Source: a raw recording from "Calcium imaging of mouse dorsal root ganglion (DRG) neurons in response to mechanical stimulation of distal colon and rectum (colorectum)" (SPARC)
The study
The authors keep mouse dorsal root ganglia (DRG) connected to the colorectum ex vivo, stimulate it mechanically and then chemically, and image whole ganglia to characterise colorectal afferents and locate them across spinal levels. VGLUT2 sensory neurons express GCaMP6f (brighter when calcium rises).

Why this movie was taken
It is one of many recordings, by ganglion and stimulus, and was not selected for what it shows. It films the L5 DRG of a male mouse (26.4 weeks, zymosan group), widefield. The file name indicates mucosal shear, fluid flow along the colorectal lining; onset times are not recorded. Only a small share of a ganglion's neurons serve the colon. Top: fluorescence as deposited, reduced in size. Bottom: same field, aligned, each spot's rise over its baseline relative to its surroundings (black none, white 4%), lightly smoothed in space and time; one contrast throughout. It hides field-wide changes; focus shifts, movement or debris can light it up, and rings or crescents during tissue shifts are probably dust. 175 frames, one kept in 12, over about 35 s (timed from this mouse's other recordings); brief events may be missed. Scale not recorded.

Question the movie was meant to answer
Do any neurons in this L5 ganglion change their calcium signal during the recording with mucosal shear, and if so which, when and for how long?

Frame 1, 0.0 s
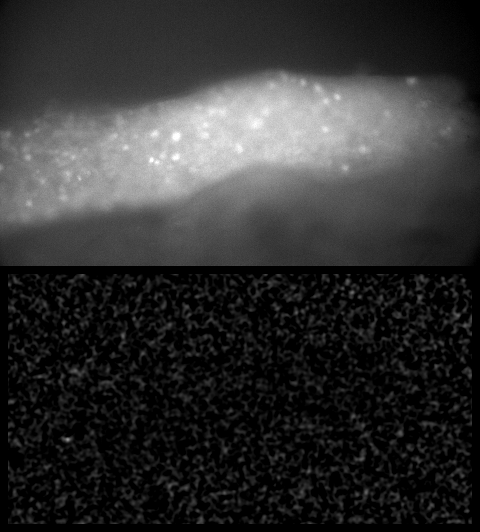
The L5 dorsal root ganglion houses the cell bodies of sensory neurons whose axons split, one branch running to peripheral targets and the other to the spinal cord. Most L5 neurons serve the hindlimb; in mice, colorectal afferents are known to concentrate in the lumbosacral (about L6-S1) and thoracolumbar ganglia, so few responders, or none, would be expected here. Fluid shear along the mucosa should deform afferent endings and open mechanically gated channels. If spikes then reach the ganglion and invade a soma, voltage-gated calcium channels open and GCaMP6f brightens quickly, decaying over roughly a second or so once firing stops. Zymosan, an inflammatory agent, may have sensitised these endings.

At the start the ganglion looks essentially quiet. Scattered VGLUT2 somata stand out from the diffuse glow of out-of-focus neurons, but their steady brightness probably reflects indicator level, resting calcium or depth, and does not by itself show firing. Relative to baseline, almost nothing exceeds noise, which is similar inside and outside the tissue. One small, faint spot lies among the clustered somata at one end of the ganglion; it could be a weakly active neuron or slight movement of a bright cell, and only its time course can decide.

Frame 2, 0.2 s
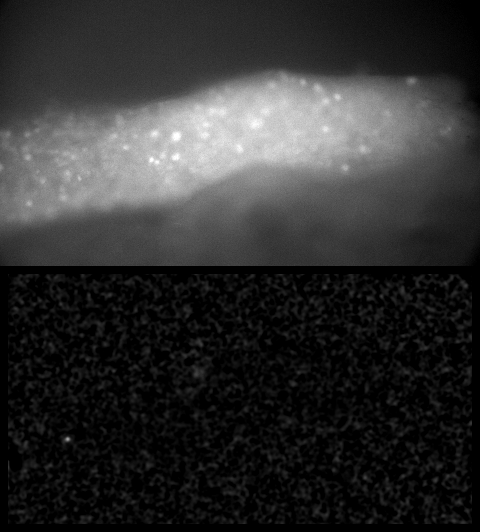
One small spot among the crowded somata at one end of the ganglion persists, now rounder and slightly clearer, in the same place as before. That makes random noise less likely, although smoothing over time means the two frames are not fully independent. It lies on one visible VGLUT2 cell body but covers only part of it, whereas calcium entering a firing soma would be expected to fill the whole cell. It was already raised when the recording began, so the movie does not show its onset. If it is a neuron, it may be firing spontaneously or its calcium may be decaying from earlier spikes; a small speck or granule, or a slight shift of a bright cell, remains possible.

A very faint, broader patch appears about halfway along the ganglion, close to its margin, barely above the background. It could be blurred light from a deeper neuron, but is too weak to call a response. The other somata look unchanged, so there is no sign yet of afferents being recruited together by shear.

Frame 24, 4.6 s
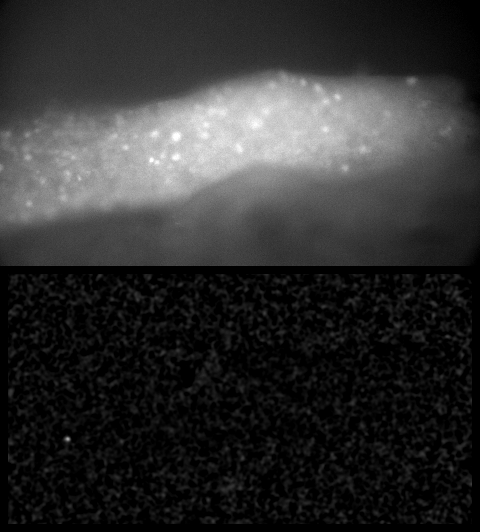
The ganglion stays largely quiet over these four seconds, and no group of VGLUT2 neurons shows a shared calcium rise that would suggest shear-driven recruitment. The one small spot among the crowded somata holds its place and nearly the same strength throughout. GCaMP6f should have faded well within this time after a single burst, so leftover calcium from spikes before the recording is now less likely. If this is a neuron, steady firing or slowly changing resting calcium would be needed to sustain it. Its lack of fluctuation and its small size, about half a soma's width, leave a small fixed brightness offset just as plausible.

The broad patch near the margin, which I suggested might be a deeper neuron, comes and goes, changes shape and at times has a dark area beside it. The ganglion itself is almost motionless over this time, so material lying over or beside the margin now seems likelier. A similar diffuse patch shows faintly around 3.8 s beyond the ganglion's opposite edge, where no soma is visible. Shear may not have begun, or may not engage afferents visible here.

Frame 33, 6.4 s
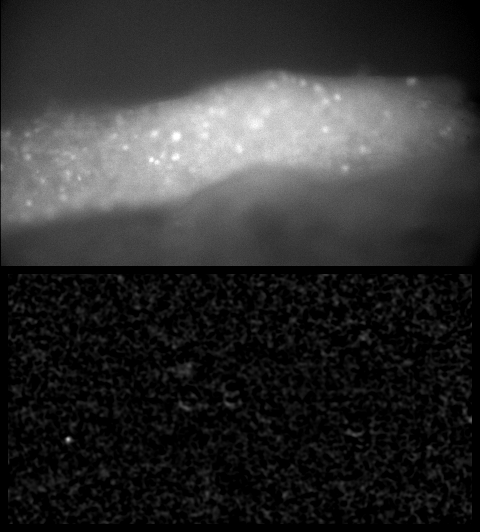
The ganglion begins to rock slightly from about 5 s, by less than a tenth of a soma's width, while its neurons still show no convincing calcium response. Several thin crescents appear together by 6.2-6.4 s, in mid-ganglion and toward its far end. A firing neuron would be expected to fill its whole soma, so simultaneous arcs fit dust or edges slipping against the realigned tissue better than calcium entry. The movement could come from fluid flow tugging on the attached colon and nerve. Similar movement also starts near 5 s in this ganglion's other shear recording and soon after in a distension recording, so it may mark the start of stimulation or handling, but it is not specific to shear and does not prove its onset.

The patch at the margin sharpens into a slanted streak at 5.6-5.8 s, is almost gone by 6.0 s and returns in another shape, again unlike one soma filling with calcium and decaying. The small spot among the crowded somata stays put with little change in strength through all this, so it gives no sign of responding to a stimulus.

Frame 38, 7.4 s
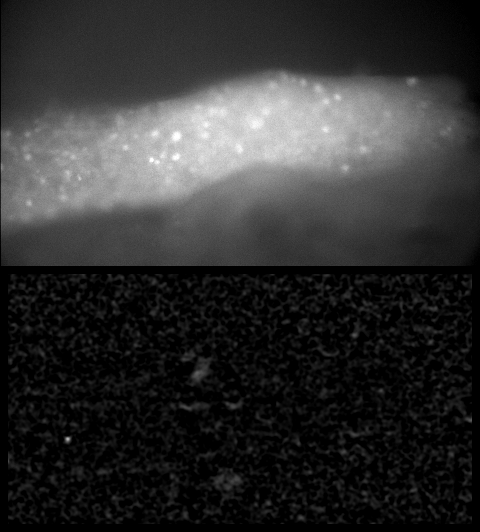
The ganglion's VGLUT2 neurons still show no convincing calcium rise. The patch at the margin fades by 7.0 s, then returns at 7.2-7.4 s displaced along the ganglion by roughly a soma's width or more, while the neighbouring somata keep their places. A firing neuron would brighten and decay in one place, so this further weakens my early idea of a deeper neuron and favours something drifting through the light path, or uneven tissue movement.

The diffuse patch beyond the ganglion's opposite edge, faint around 3.8 s, returns by 7.4 s near where a dark area had shown at 6.6 s. No ganglion soma is visible there, so calcium entry is an unlikely source. The mid-ganglion arcs persist and, with a fainter one elsewhere, curve the same way, as a shared small shift would produce; the ganglion is still rocking. The small spot among the crowded somata remains nearly steady, so neither it nor any other neuron reveals when shear acts.

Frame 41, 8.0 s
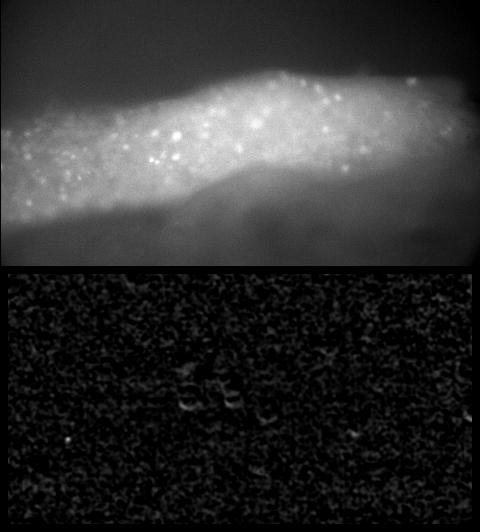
The ganglion keeps rocking back and forth by less than a tenth of a soma's width, and its VGLUT2 neurons still show no clear calcium response. Between 7.6 and 8.0 s the mid-ganglion arcs sharpen together, and a fainter third strengthens beside them. All are brighter on the same side, and the two strongest have dark centres. Calcium entering a soma would fill it rather than light one rim, so dust or tissue edges displaced against the realigned image remain the better reading.

One mark toward the far end, near the ganglion's margin and close to a bright soma, becomes more compact by 8.0 s. It could be a neuron beginning to fire, but it grows out of an earlier faint arc and brightens along with the others, so movement is likelier. A calcium transient should outlast the shift, then decay in place.

The patch beyond the ganglion fades by 7.8 s. The small spot among the crowded somata stays nearly steady, with no sign of shear-driven recruitment.

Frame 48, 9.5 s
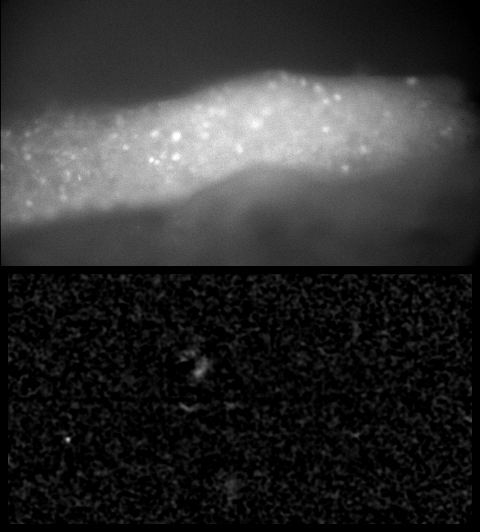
The ganglion goes on rocking rather than settling, and none of its VGLUT2 neurons shows a convincing calcium response. The mid-ganglion arcs weaken by 8.9 s and the third disappears. The compact mark near a bright soma at the far margin fades by 8.4 s, then returns only as a faint streak around 8.9-9.3 s. This fails the test I set for a calcium transient, which should have outlasted the shift and decayed in place, so movement is the better reading.

The patch at the margin brightens at 8.4 s, shrinks beside a dark area by 8.9 s, and brightens again at 9.5 s. With the 7.4 s appearance, peaks fall roughly a second apart, close to the pace at which the ganglion rocks. Rhythmic firing could repeat this way, but would not move light and dark areas around. Pulsing fluid or rhythmically tugged material is likelier, especially as the patch beyond the ganglion returns at 9.5 s, as at 7.4 s. The small spot stays steady, so shear-driven recruitment remains undetected.

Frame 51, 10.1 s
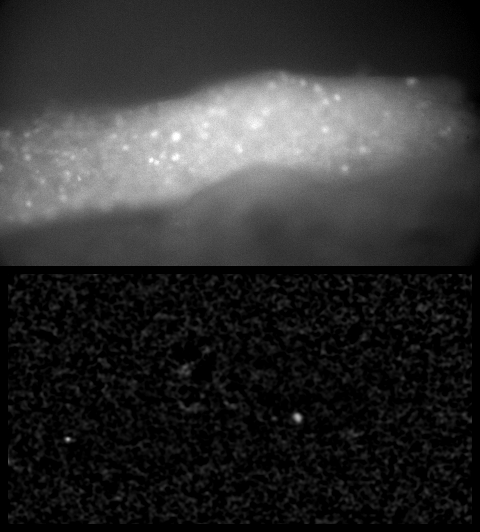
One neuron near the ganglion's margin, in its wider half, now probably fires, giving the first convincing calcium response here. Its signal is absent at 9.7 s and appears at 9.9 s as a filled, round spot about the size of nearby somata. In the unsmoothed fluorescence it stands roughly 2.5% above its surroundings at 9.9 s and is still as high at 10.1 s. This suits spikes invading the soma and opening calcium channels, with GCaMP6f brightening within a few tenths of a second. No bright cell stands out there in the raw fluorescence, so this neuron was probably dim at rest.

Movement fits less well: the ganglion has been rocking for five seconds without lighting this soma, and the mid-ganglion arcs do not strengthen with it. Staying in place and decaying there would support firing. A much fainter spot beside it is too weak to call.

A lone responder could be a colorectal afferent activated by shear, or a spontaneously active neuron. The patch at the margin vanishes and returns displaced, again unlike a soma, and the earlier small spot stays steady.

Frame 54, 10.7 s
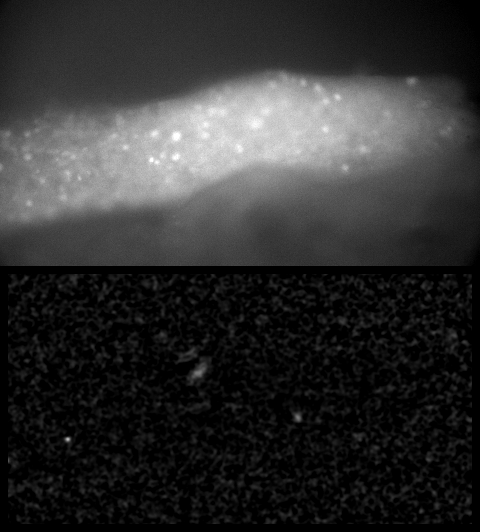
The neuron near the margin completes most of a brief calcium transient, probably set off by at least two spikes. Its fluorescence, level between 9.9 and 10.1 s, doubles to about 5.5% at 10.3 s, a second step that needs further calcium entry. It then falls to about 3% at 10.5 s and 1.5% at 10.7 s, all in the same place. This passes the test I set of staying put and decaying there, so firing is now the stronger reading. Once spikes stop, calcium channels close, and pumps and buffers clear the calcium, letting GCaMP6f dim. The fall roughly halves every 0.2 s, a smooth decay of the kind expected of this fast indicator after brief firing; in similar preparations GCaMP6f separates single spikes up to about 4 per second (PMC6513768).

No other VGLUT2 neuron joins in, and the faint spot beside this one fades into noise. A brief, solitary response does not look like sustained shear drive, though a rapidly adapting colorectal afferent could fire this way, as could a spontaneously active cell. Repeat firing would help decide. The patch at the margin returns displaced by 10.5 s, again like movement, and the small steady spot is unchanged.

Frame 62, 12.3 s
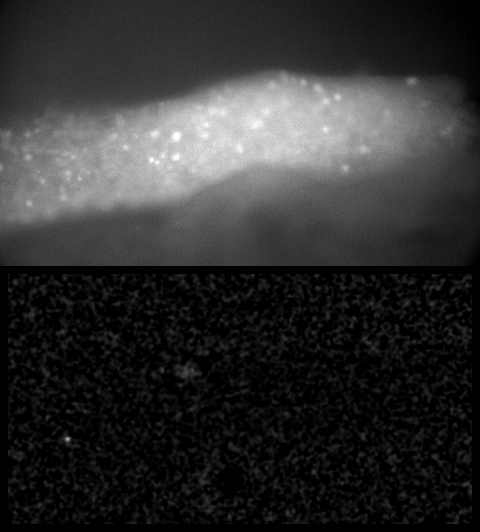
The neuron near the margin finishes its calcium transient and returns to baseline, probably because firing has stopped and pumps are clearing the remaining calcium. Its spot is still just visible in the same place at 10.9 s and is lost in noise by 11.3 s, so the whole event lasts about 1 to 1.4 s. The tail continues the decay seen since 10.3 s, with a time constant near 0.3 s, so no further spikes are needed to explain it. The neuron does not fire detectably again by 12.3 s, and no other VGLUT2 neuron joins it. One isolated event cannot separate a rapidly adapting shear response from spontaneous firing.

The patch at the margin disappears at 11.3 s, returns at 11.5-11.7 s beside a dark area, and reappears displaced at 12.3 s. The patch beyond the ganglion turns dark by then. Roughly one-second recurrence, while the ganglion itself still rocks, suggests pulsing fluid or rhythmically tugged material. The small steady spot persists.

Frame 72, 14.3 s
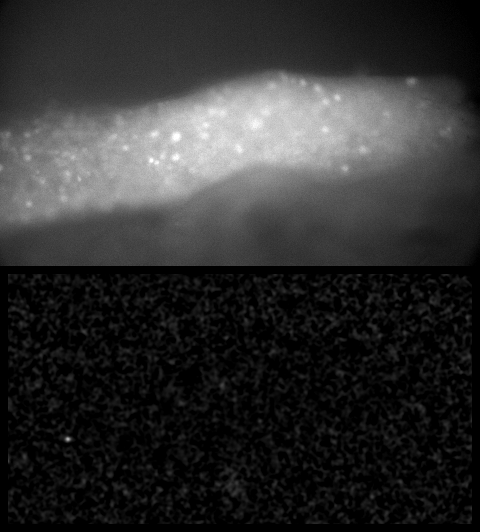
The ganglion's neurons fall quiet again over these two seconds. The neuron that fired near the margin shows no clear second transient, and no group of VGLUT2 somata brightens together. If shear is acting by now, it is not driving sustained or repeated firing strong enough to detect here; if it has not begun, the earlier event was spontaneous. A very faint spot at the margin toward the far end at 13.7-13.9 s is lost by 14.3 s, too weak to count as firing.

The patch at the margin shrinks and shifts at 12.7 s, is gone by 12.9 s and gives way to a dark area around 13.7-13.9 s. The patch beyond the ganglion returns faintly at 14.3 s. The ganglion makes its sharpest jumps so far between 12.9 and 13.9 s, and the roughly one-second recurrence breaks off at the same time. A change in how the tissue is being moved explains both better than any neuron's firing.

The small spot among the crowded somata stays steady, again more like a fixed offset than a changing neuron.

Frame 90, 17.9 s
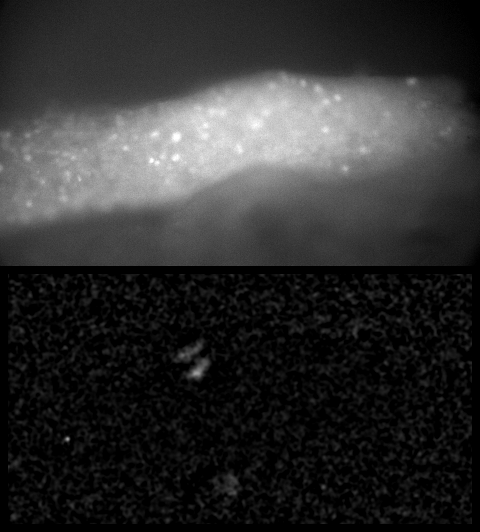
The ganglion's VGLUT2 neurons stay quiet through these 3.6 seconds: the neuron that fired near 10 s gives no clear second transient, and no other soma brightens and decays in place. More than seven seconds of silence argue against sustained shear drive to that cell, though shear may still be absent or its ending may have adapted.

The strongest change is the patch at the margin. It turns into a dark slanted streak at 15.5 s, is nearly gone by 16.7 s, then grows into two parallel streaks by 17.9 s. The ganglion reaches one end of a slow drift near 15.5 s and springs back between 16.3 and 17.1 s, just before the streaks grow. Neither streak fills a rounded soma, and the pair straddles the ganglion's edge. A moving edge, a loose strand of capsule or overlying material pulled along with the tissue fits better than calcium entry.

The patch beyond the ganglion weakens around 15.5-16.1 s and returns by 16.7 s, before the streaks grow, so the two need not share one cause. The small spot remains nearly steady, perhaps slightly fainter by 17.9 s.

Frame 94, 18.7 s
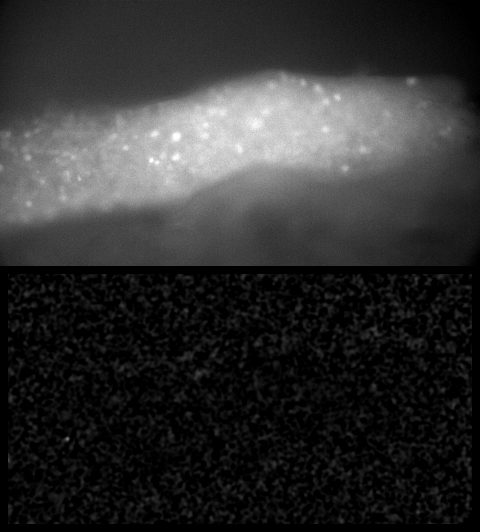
The ganglion's VGLUT2 neurons remain quiet, and the clearest change is the loss of signals that probably never came from calcium. Of the paired streaks at the margin, the outer fades first. The inner draws into a more compact spot by 18.3 s, weakens by 18.5 s and is almost gone by 18.7 s. On its own, that fall over about half a second could pass for GCaMP6f dimming after a neuron stops firing. However, it began as one of two streaks straddling the tissue edge, and the patch beyond the ganglion, where no soma is visible, fades over the same few tenths of a second. Shared timing makes a common cause, such as tissue or overlying material settling back, more plausible here than when the patch returned before the streaks grew.

The neuron that fired near 10 s gives no second transient. The small spot among the crowded somata is now clearly dimming, to roughly 60% of its earlier rise by 18.7 s and beyond its usual flicker, so it is not a fixed offset. No shear-driven recruitment is evident.

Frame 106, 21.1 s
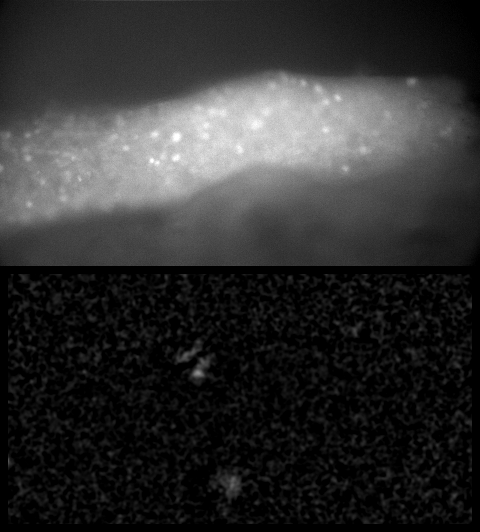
The ganglion's VGLUT2 neurons give no convincing calcium response over these 2.4 seconds, and the neuron that fired near 10 s stays silent. The main changes probably come from moving tissue or overlying material. At the margin, a slanted dark area appears by 19.5 s, shrinks and is gone by 20.7 s, and paired streaks return by 21.1 s, again straddling the ganglion's edge. The ganglion again reaches one end of its slow drift near 19.5 s and springs back by 20.9 s, so the dark-then-paired sequence follows the tissue's movement rather than one soma's calcium.

The patch beyond the ganglion returns by 19.1 s and strengthens while the margin is dark, so it does not simply follow the streaks. A very faint spot farther along the same margin flickers from 19.5 s, too weak to call firing.

The small spot among the crowded somata goes on fading and is lost in noise by 21.1 s. The loss is confined to an area about half a soma's width, and its neighbours do not dim with it, so general bleaching or focus drift fits poorly. A small bright granule or speck moving or dimming, or a local calcium change in one cell, could explain it; shear-driven recruitment remains undetected.

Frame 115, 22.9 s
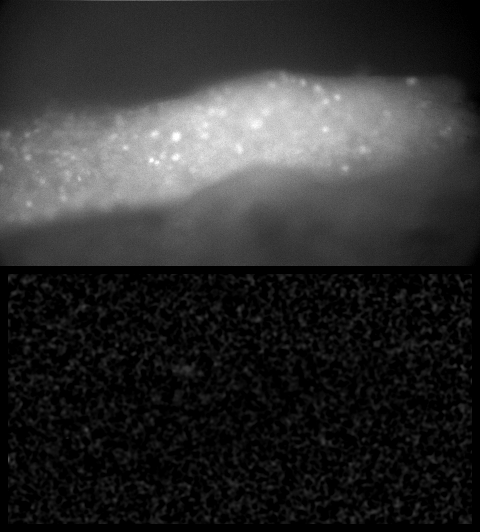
The ganglion's VGLUT2 neurons stay quiet, and the interval ends with almost nothing above noise, so no afferent is holding a detectable calcium rise. The paired streaks at the margin strengthen until about 21.7 s and persist to 22.1 s. They then fade over roughly half a second, the outer first, leaving only a trace by 22.9 s. A calcium decay could be that fast, but the two-part shape across the ganglion's edge still argues against one soma. The patch beyond the ganglion also fades from 22.3 s, the second time both have disappeared together, which favours a partly common cause, probably tissue or overlying material moving back as the ganglion drifts.

The very faint spot farther along the margin shows again at 21.3-21.9 s, then is lost. It rises and falls with the streaks, and is still too weak to call firing. The neuron that fired near 10 s gives no second transient.

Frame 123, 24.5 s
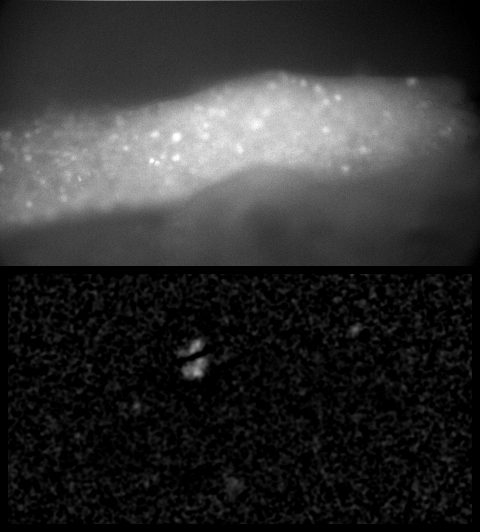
The ganglion's VGLUT2 neurons still show no convincing calcium response, and what changes is probably moving tissue or overlying material. At the margin, a slanted dark area opens from 23.1 s and persists to 23.9 s; by 24.3 s the paired streaks replace it, and they strengthen by 24.5 s. A soma could brighten that fast, but this dark-then-paired sequence across the ganglion's edge also occurred before 21.1 s and fits something sliding along the edge. The patch beyond the ganglion returns faintly at 24.5 s.

Farther along, at or just outside the same margin, a compact spot appears at 23.5-23.7 s, weakens by 23.9 s and returns at 24.5 s, displaced by about a soma's width. A neuron firing twice would light up in the same place, so drifting material is likelier.

A very faint spot among somata at 24.5 s needs to persist before it suggests firing. The neuron active near 10 s remains silent.

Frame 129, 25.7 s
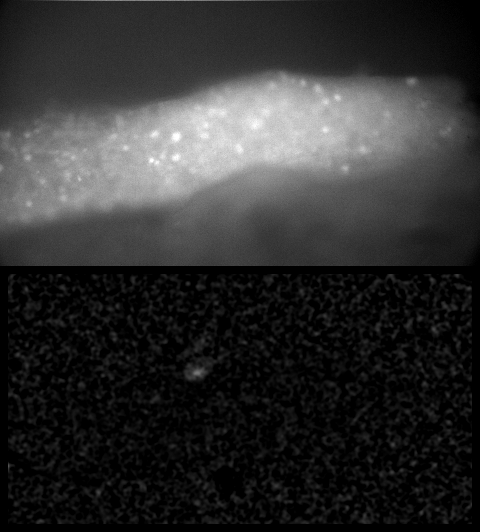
The ganglion's VGLUT2 neurons still show no convincing calcium response, and the signals that fade here probably come from tissue or overlying material moving back. The paired streaks stay strong to about 24.9 s, then the outer fades first and the inner shrinks to a weak oval by 25.7 s. That remnant alone could pass for a decaying soma, but the same outer-then-inner order was seen near 18 and 22 s. The patch beyond the ganglion is lost by 25.3 s and dark by 25.7 s, a third roughly shared disappearance, although it leads the streaks.

The compact spot farther along holds its place from 24.5 to 25.3 s and is gone by 25.5 s. That duration would suit a brief transient, but it lies just outside the tissue edge, where no soma is resolved, and fades with the other signals, so movement remains likelier.

The faint spot among somata keeps its strength to 24.7 s, fades at 24.9 s and is gone by 25.3 s. It is round, soma-sized and lasts about 0.8 s, which would suit a spike or two. However, it rises only about 1% and began as the ganglion jumped near 24.3 s, so it is a weak candidate at most. The neuron active near 10 s stays silent, so shear-driven recruitment remains undetected.

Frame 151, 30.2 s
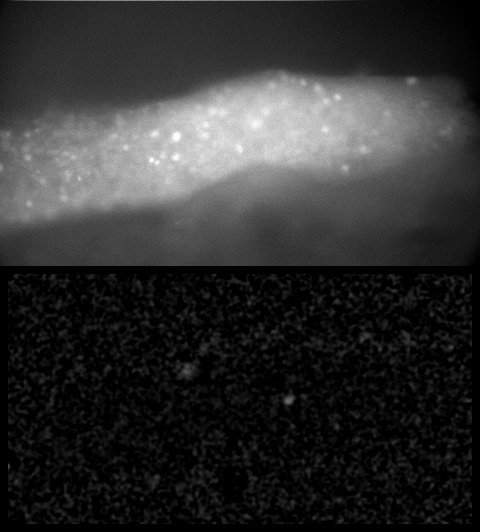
A second VGLUT2 neuron probably begins to fire, this time inside the wider half of the ganglion. Its compact, filled, soma-sized spot is absent up to 30.0 s in the unsmoothed fluorescence and about 3% above its surroundings at 30.2 s, as expected if spikes open calcium channels and GCaMP6f brightens quickly. No bright cell stands out there in the raw fluorescence, so it would be dim at rest. It lies about two to three soma widths from the neuron active near 10 s, so it is a different cell. A faint patch returns at the margin at the same time, but the ganglion has been almost still since about 28.5 s, so movement is a poor explanation; decay in place would favour firing further.

Before this, the neurons were quiet. The marginal streaks gave way to a dark area by 26.6 s, returned strongly at 28.0 s, just after the ganglion sprang back, and were gone by 28.8 s, again like sliding tissue. The spot just outside the margin came and went too, where a faint wisp projects from the ganglion's edge, perhaps capsule or connective tissue. If the rocking since 5 s marks the stimulus, this neuron starts after it ends, so one candidate does not establish shear-driven recruitment.

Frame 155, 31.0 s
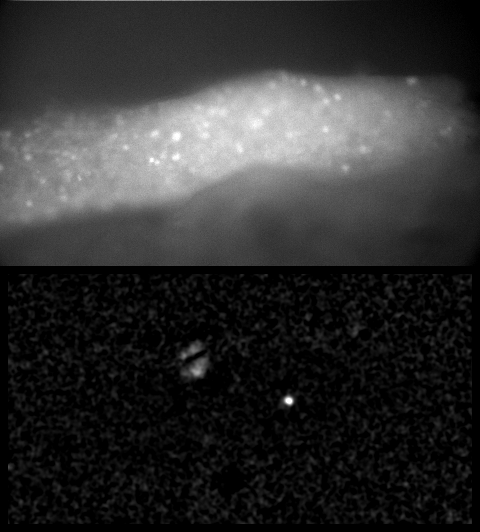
The second neuron, inside the wider half of the ganglion, is now very probably firing, and the calcium in its soma is building in two steps. The first rise, about 3% at 30.2 s, sags to about 2% by 30.6-30.8 s; the signal then jumps to about 7.5% at 31.0 s, beyond the top of the display range. GCaMP6f decays more slowly than the gap between spikes in a burst, so a first spike or two followed by a faster burst, adding calcium to what remained, would produce this second climb. The spot stays round, filled and in place.

The paired streaks at the margin also return from 30.6 s, so movement deserves a check. The ganglion itself is nearly still, the streaks' earlier returns did not light this soma, and brighter somata nearby show no arcs now, which favours calcium entry. The response is already stronger than the one near 10 s. Shear could be driving a colorectal afferent here, but with no stimulus time and no other neuron joining, spontaneous firing remains possible.

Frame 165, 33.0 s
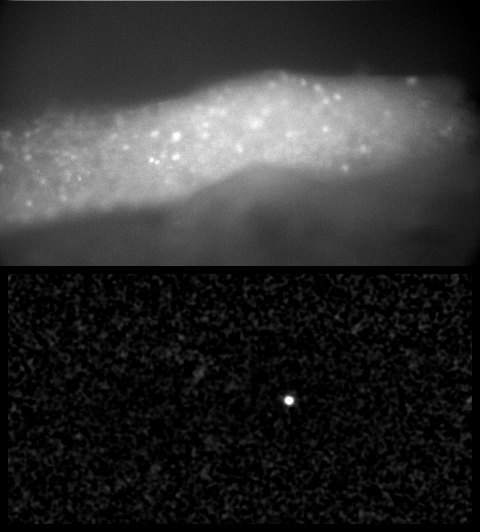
The second neuron, inside the wider half of the ganglion, keeps firing, probably in repeated bursts, and has now held its calcium raised for nearly three seconds. The display limit hides part of this, but the unsmoothed fluorescence falls from about 7.5% to 3.5% by 31.8 s, leaps to 9-10% at 32.0-32.2 s, sinks to about 7% at 32.6 s and rises again to 9% at 32.8 s. Each fall and recovery in one soma suggests that firing paused or slowed, letting pumps begin clearing calcium, before new spikes reopened the channels. Counting from 30.2 s, the rises come roughly 0.8 to 1 s apart, though sampling could miss briefer ones.

Movement is now an unlikely explanation: the marginal streaks fade by 32.0 s, return at 32.4-32.6 s and fade again by 33.0 s, while this soma stays bright and in place and the ganglion hardly moves. The response already outlasts the one near 10 s, about 1 to 1.4 s. Repeated firing would suit a slowly adapting afferent if shear is still acting, but the ganglion stopped rocking before it began, so spontaneous activity, perhaps promoted by zymosan, is at least as likely. No other VGLUT2 neuron joins in.

